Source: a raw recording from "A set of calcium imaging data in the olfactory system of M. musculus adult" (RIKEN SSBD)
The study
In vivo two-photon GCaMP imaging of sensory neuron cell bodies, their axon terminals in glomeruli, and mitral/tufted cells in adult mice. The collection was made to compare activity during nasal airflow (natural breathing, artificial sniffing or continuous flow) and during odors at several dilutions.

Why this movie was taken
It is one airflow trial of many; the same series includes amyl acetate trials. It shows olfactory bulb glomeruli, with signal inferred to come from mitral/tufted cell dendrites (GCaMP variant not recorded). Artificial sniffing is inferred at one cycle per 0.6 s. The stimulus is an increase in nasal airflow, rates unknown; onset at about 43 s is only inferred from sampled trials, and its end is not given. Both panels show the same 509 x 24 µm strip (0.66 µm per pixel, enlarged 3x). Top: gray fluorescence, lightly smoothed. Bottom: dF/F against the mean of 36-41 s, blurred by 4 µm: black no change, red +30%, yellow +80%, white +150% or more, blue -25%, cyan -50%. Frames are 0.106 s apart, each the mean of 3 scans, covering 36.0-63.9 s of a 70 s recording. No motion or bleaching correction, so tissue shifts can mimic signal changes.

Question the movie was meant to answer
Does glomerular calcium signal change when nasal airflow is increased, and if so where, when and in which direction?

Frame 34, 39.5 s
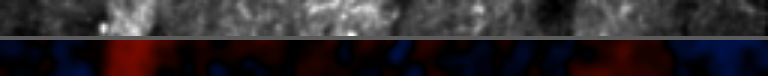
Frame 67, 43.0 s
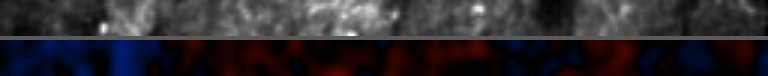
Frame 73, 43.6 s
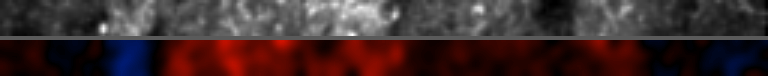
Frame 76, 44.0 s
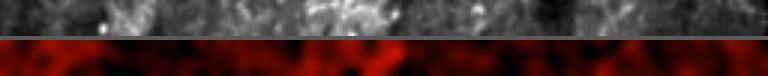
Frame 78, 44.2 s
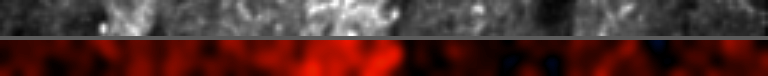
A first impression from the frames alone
The glomerulus's irregular bursts may be sniff-gated events with skipped sniffs. The notes call these swings slow and spontaneous, yet their logged peak times fall on one 0.6 s grid. Peaks at about 37.9, 39.7, 40.8, 44.5, 45.1, 46.3, 47.5, 48.7, 49.3, 49.9, 50.5, 52.3, 53.0, 54.7 and 59.0 s all lie within about 0.1 s of it. Only 45.5 and 47.1 s miss, by about 0.2 s. The pre-step peaks fit even though this glomerulus showed almost no regular sniff beat then. The grid phase matches the far-side neuropil, not the earlier-peaking adjoining neuropil. Inference: sniff input arrives every cycle but triggers a glomerulus-wide burst only on some cycles, as expected if coupled tufted/mitral dendrites are near threshold or recovering from inhibition. Airflow would then raise burst probability as well as size. A small ripple riding on an independent slow wave could also place local maxima on this grid.

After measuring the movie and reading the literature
Glomerulus bursts: skipped-sniff gating not shown
The irregular brightenings of one smell-processing unit do tend to peak at one moment of the artificial sniff cycle, but an ordinary small sniff ripple on a wandering slow signal gives the same pattern, so triggering on only some sniffs is not shown, although long or loosely timed triggering could not be ruled out.

The first reader proposed that one glomerulus fires glomerulus-wide bursts on only some artificial sniffs. Deciding this needs nasal pressure, a varied sniff period and repeated airflow trials; none exists here. What can be tested is whether burst timing exceeds what a sniff ripple on an independent slow signal would give. In this one glomerulus it does not: 0 of 8 step-epoch statistics exceed surrogates (p = 0.55-1.00).

The raw observation partly holds. All 17 listed maxima exist, and they cluster (R = 0.74). Detected blind, 19 of 31 peaks lie within 0.1 s of the grid, but only 3 of 7 before the step; one of the largest events, at 47.1 s, misses. The fluctuations are tissue signal: the glomerulus's halves agree and the bright spot hardly moves.

Peak clustering alone does not mean gating, because a periodic ripple pulls local maxima to its crest. During the step the ripple is about 0.11 dF/F peak to peak, against 0.04 before, and is partly the glomerulus's own, falling at both borders. Derivative variance concentrated at one sniff phase is the most sensitive sign of gating. It is 0.05 here, below even ungated simulations (0.13-0.18) and far below brief gated ones (0.56-0.61).

Some results lean the other way. Post-step peaks exceeded surrogates (p = 0.02-0.03, 2 of 32 statistics), while post-step onsets did not (0.53-1.00); the largest peaks gave p = 0.09. Per-cycle amplitude looks variable (0.056 +/- 0.036, 17 cycles), but quadrature varies almost as much (SD 0.031; ratio 1.35, p = 0.28). That control is weak: it detects brief gating in at most 54% of step-epoch simulations. Overall, brief tight gating would have been seen in 96-100% of runs, but long or partial gating in only 10-52%. Several real bursts are long, so loose gating stays open, at about 12%.

Processing matters little but not nothing. Averaging three scans blurs timing by about 0.1 s and smoothing lowers noise; neither creates a 0.6 s rhythm. Peak-picking from excerpts inflated the apparent fit. The trace lacks the first 36 s.

The amyl acetate trial of the same strip shows irregular swings and no excess either; it is not a replicate.

The known biology suffices. Clean-air sniffing drives summed mitral/tufted calcium responses (PMC3610170), deodorized airflow synchronizes mitral/tufted firing (PMC3027679), and locking strength varies (PMC7378796). Nothing new is established. The source paper could not be read.

Seen: clustering no greater than the null. Untested: what drives the slow activity, and whether airflow acts mechanically.

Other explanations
1. Brief, tightly timed glomerulus-wide bursts on only some sniffs (the first reader's strong form): about 4%. For: raw peaks cluster at the ripple's phase. Against: whole-trace derivative variance 0.05 versus 0.56-0.61 expected; 47.1 s event off-grid.
2. Long, loose or partial gating, or ripple gain varying with slow state: about 16%. For: step-epoch ripple larger (0.042 to 0.109 peak to peak); amplitude-level correlation +0.35; several bursts are long, where power is low. Against: correlation -0.23 in the odor movie; variance measure lower than most such simulations predict.
3. Ripple wholly from out-of-focus neuropil: about 3%. For: same phase as left neuropil and similar size before the step. Against: during the step amplitude is 0.020-0.025 F units inside but 0.007-0.009 at both borders. The nearest left neuropil peaks at 0.020.
4. Movement, saturation or frame artefact: under 2%.

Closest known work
Nearest: PMC3610170 (opened in passages): mitral/tufted calcium rises with clean-air sniffing; irregular awake activity largely explained by summing sniff-triggered averages. Same: additive sniff responses. Differs: natural breathing, no airflow step. What is left as new here: nothing established, only an untested loose-gating possibility.
PMC7378796 (opened in passages): in awake mice 68.9% of tufted and 17.9% of mitral cells lock to sniffs. Same: uneven sniff locking. Differs: averages, no cycle skipping.
PMC3027679 (opened in passages): rats with controlled nasal flow; deodorized airflow synchronizes mitral/tufted spontaneous firing to respiration. Differs: spikes and LFP.
PMC4254087 (opened in passages): rat mitral cells have slow bursts (>100 s) with respiratory entrainment inside. Differs: far slower, asynchronous single cells.
PMC5179112 (opened in passages): respiration gates sensory responses of mitral-layer units. Differs: optogenetic input.

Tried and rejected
Raw Rayleigh test on peaks: significant but cannot separate gating from ripple. Low-passed events: only 6 and 8; intervals are not integer multiples of 0.6 s (10.85, 4.63, 2.63, 9.98, 3.89 cycles). Single-phase per-cycle amplitude (CV 0.77) suggested skipping; the quadrature control removed that reason, but power simulations show the control is weak, so I no longer call it the most direct disproof. Neuropil bleed as sole source: a check. Gain modulation by slow level: opposite signs in the two movies.

